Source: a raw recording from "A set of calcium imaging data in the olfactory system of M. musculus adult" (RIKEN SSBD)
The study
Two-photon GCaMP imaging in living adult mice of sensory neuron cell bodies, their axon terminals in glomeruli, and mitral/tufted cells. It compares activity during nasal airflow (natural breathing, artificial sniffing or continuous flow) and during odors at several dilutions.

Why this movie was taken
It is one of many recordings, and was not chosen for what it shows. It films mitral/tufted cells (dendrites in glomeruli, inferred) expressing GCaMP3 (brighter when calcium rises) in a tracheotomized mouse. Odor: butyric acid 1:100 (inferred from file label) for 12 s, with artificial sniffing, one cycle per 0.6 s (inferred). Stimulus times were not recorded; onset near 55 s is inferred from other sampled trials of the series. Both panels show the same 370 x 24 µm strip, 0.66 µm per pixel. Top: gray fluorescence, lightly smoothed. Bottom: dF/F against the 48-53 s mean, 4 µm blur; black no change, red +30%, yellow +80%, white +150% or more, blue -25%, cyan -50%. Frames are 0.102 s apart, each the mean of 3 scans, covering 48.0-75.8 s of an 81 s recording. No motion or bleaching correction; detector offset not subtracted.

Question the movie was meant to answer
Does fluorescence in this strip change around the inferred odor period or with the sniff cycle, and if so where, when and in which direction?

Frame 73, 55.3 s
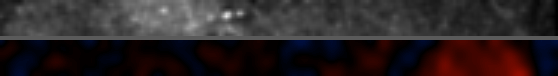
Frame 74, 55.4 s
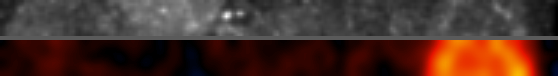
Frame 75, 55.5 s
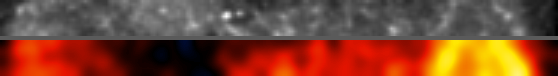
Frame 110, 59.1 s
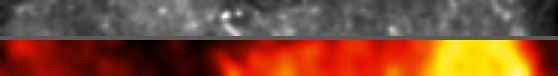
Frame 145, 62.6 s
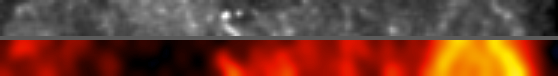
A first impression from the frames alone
One glomerulus leads its neighbours by about 0.1 s at odor onset and on every sniff. At 55.3-55.4 s only the first domain is raised (about 10%, then 40-50%), while tissue outside stays within about 7% of baseline. The middle stretch and distant end join at 55.5 s. The lag was measured again on later sniffs (0.07-0.1 s). At 66.3 s the first domain has already rebounded while the others are still near trough. The middle stretch and the far end rise together, so this is not a wave spreading from the first domain. Stronger or higher-affinity receptor input reaching threshold earlier in each inhalation is the likely inference. Different circuit delays, or a mix of tufted and mitral dendrites, could also produce it. The stable lag through 12 s is notable because the first domain's amplitude falls substantially, and a pure threshold-crossing account predicts that the lead should shrink.

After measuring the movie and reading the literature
One smell-map unit leads its neighbours each sniff
In a mouse smelling butyric acid, one glomerulus in the imaged strip brightens about 0.1 s before its neighbours at odor onset and throughout the sniffs that follow, in four of four repeats of this one field; why it leads was not tested.

What was not tested comes first. Receptor axons, other dilutions, recorded airflow and unaveraged scans were not available, so the cause of the lead is open. Everything below concerns one field, one odor at one dilution, four trials, and probably one mouse.

Each sniff brings odor to the nose as a pulse, and glomeruli fed by different receptors can answer at different moments of it. In this strip the arch-shaped domain at the dim end (G1) reaches 0.11 and 0.46 dF/F at frames 73 and 74, while the middle and far regions are still at 0.01-0.08. On the first pulse the middle reaches half of its peak 86-121 ms after G1, in 4 of 4 trials. Afterwards the lag is positive in 68 of 68 overlapping sniff windows for both regions, averaging 96.7 ms for the middle and 86.2 ms for the far end. Lag steps at the G1 border, and the far end is slightly ahead of the middle, so nothing spreads outward.

Image handling is an unlikely cause. The regions share rows and frames, imposed delays are recovered at this sampling, and blur would only soften the border. Size alone is unlikely too: scaled-down G1 is not delayed, and columns matched to its pulse amplitude still lag 79-108 ms. Weaker columns outside G1 do lag more (Spearman -0.57), which leaves room for a real strength-latency relation.

In clean air the ripples are closer in step: middle -11 and -0.4 ms, far +20 and +50 ms, before and after odor. This argues against a fixed offset. It does not show that G1 shares the airflow rhythm, because the dim edge of the strip ripples as much as G1. The apparent odor-driven advance of G1, 75-108 ms, shrinks to 38-69 ms if the sniff rate is 0.01 Hz higher. I treat it as tentative.

The lag lengthens slightly, from 83 to 102 ms, as G1 adapts from 0.90 to 0.57. Its relation to relative pulse amplitude is weak or absent, so the stable lead neither proves nor refutes the first reader's threshold account. Earlier or stronger receptor input remains the favoured inference; a bulb-circuit delay is the main rival.

Glomerulus-set latency of this size is already known: about 150 ms across juxtaglomerular cells (PMC6397951), with related findings in receptor inputs (PMC6597857) and glutamate input (PMC8059884). Stronger responses start earlier (PMC12236928). What remains is a clean further case whose lead persists through 12 s of sniffing. The likely source paper, Iwata 2017, is about phase coding by title and could not be opened, so even this may be in it.

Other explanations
1. Bulb-circuit delay of the neighbours, or a different tufted/mitral mix. For: the signal is dendritic. No test available; not excluded, about 30%.
2. Amplitude or detection effect. For: G1 is the largest response, and lag falls with amplitude across other columns (Spearman -0.57). Against: scaled-down G1 is not delayed; amplitude-matched columns lag 79-108 ms; columns 280-310 at 0.70 lag 106 ms while the dim G1 rim at 0.37 lags 14 ms. About 3% as the whole cause. This does not exclude a true biological strength-latency relation.
3. Indicator nonlinearity. Against: full-size lead on the first pulse from baseline (4 of 4). About 5%, minor.
4. Scan timing, averaging, colour mapping, excerpting, motion. Regions share image rows and three-scan averages, so each is shifted alike; imposed delays were recovered at this sampling; the 4 um blur can only soften the border; the gray panel shows the same order; sniff-rate motion along the strip in odor was 0.17-0.18 displayed pixels in three trials, while registration failed in trial 12 (3.5 pixels). About 1%.
5. Spread from G1. Against: step profile, far slightly ahead of mid. About 2%.

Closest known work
Nearest opened: PMC6397951 (passages): juxtaglomerular cells, onset latencies over about 150 ms, set mainly by the glomerulus. Same: glomerulus-set latency of this size. Differs: interneurons. Left as new: only that one field's dendritic lag persists across 12 s of sniffing.
PMC6597857 (passages): artificial inhalation; glomerulus- and odorant-specific receptor-input latencies; slow inhalation averages.
PMC8059884 (passages): glutamate onto mitral/tufted dendrites; glomeruli in one field differ in latency for one odor; awake median range in a field 27 ms, smaller than here.
PMC12236928 (preprint, passages): stronger responses start earlier, pre- and postsynaptically.
PMC13116878 (passages): cites airflow responses from Iwata 2017.
Spors 2006 and Iwata 2017: seen only as citations, not opened.

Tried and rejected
Narrowed after re-checking: the claim that odor moves G1 82 ms earlier than its own airflow phase is now tentative, because of the edge ripple and the rate dependence. The fitted pre-air rate (1.6615-1.6675 Hz) also exceeds the odor rate (1.6545-1.658 Hz) in all four trials.
Withdrawn: 'the middle adapts relatively more' as an explanation of the stable lag. Its pulse amplitude falls 0.22 to 0.118 against 0.187 to 0.13 in G1, but from the second window both fall by about 30%, and lag relates to the amplitude ratio only weakly for mid (r 0.24, p 0.048) and not for far (r -0.02). So the stable lag neither proves nor refutes a strength account.
Motion: registration is approximate, because odor brightening affects it, and it failed in trial 12. Gray-panel dF/F is larger than map dF/F because its black level is unknown, so it was used only for order in time. No repeated frames.

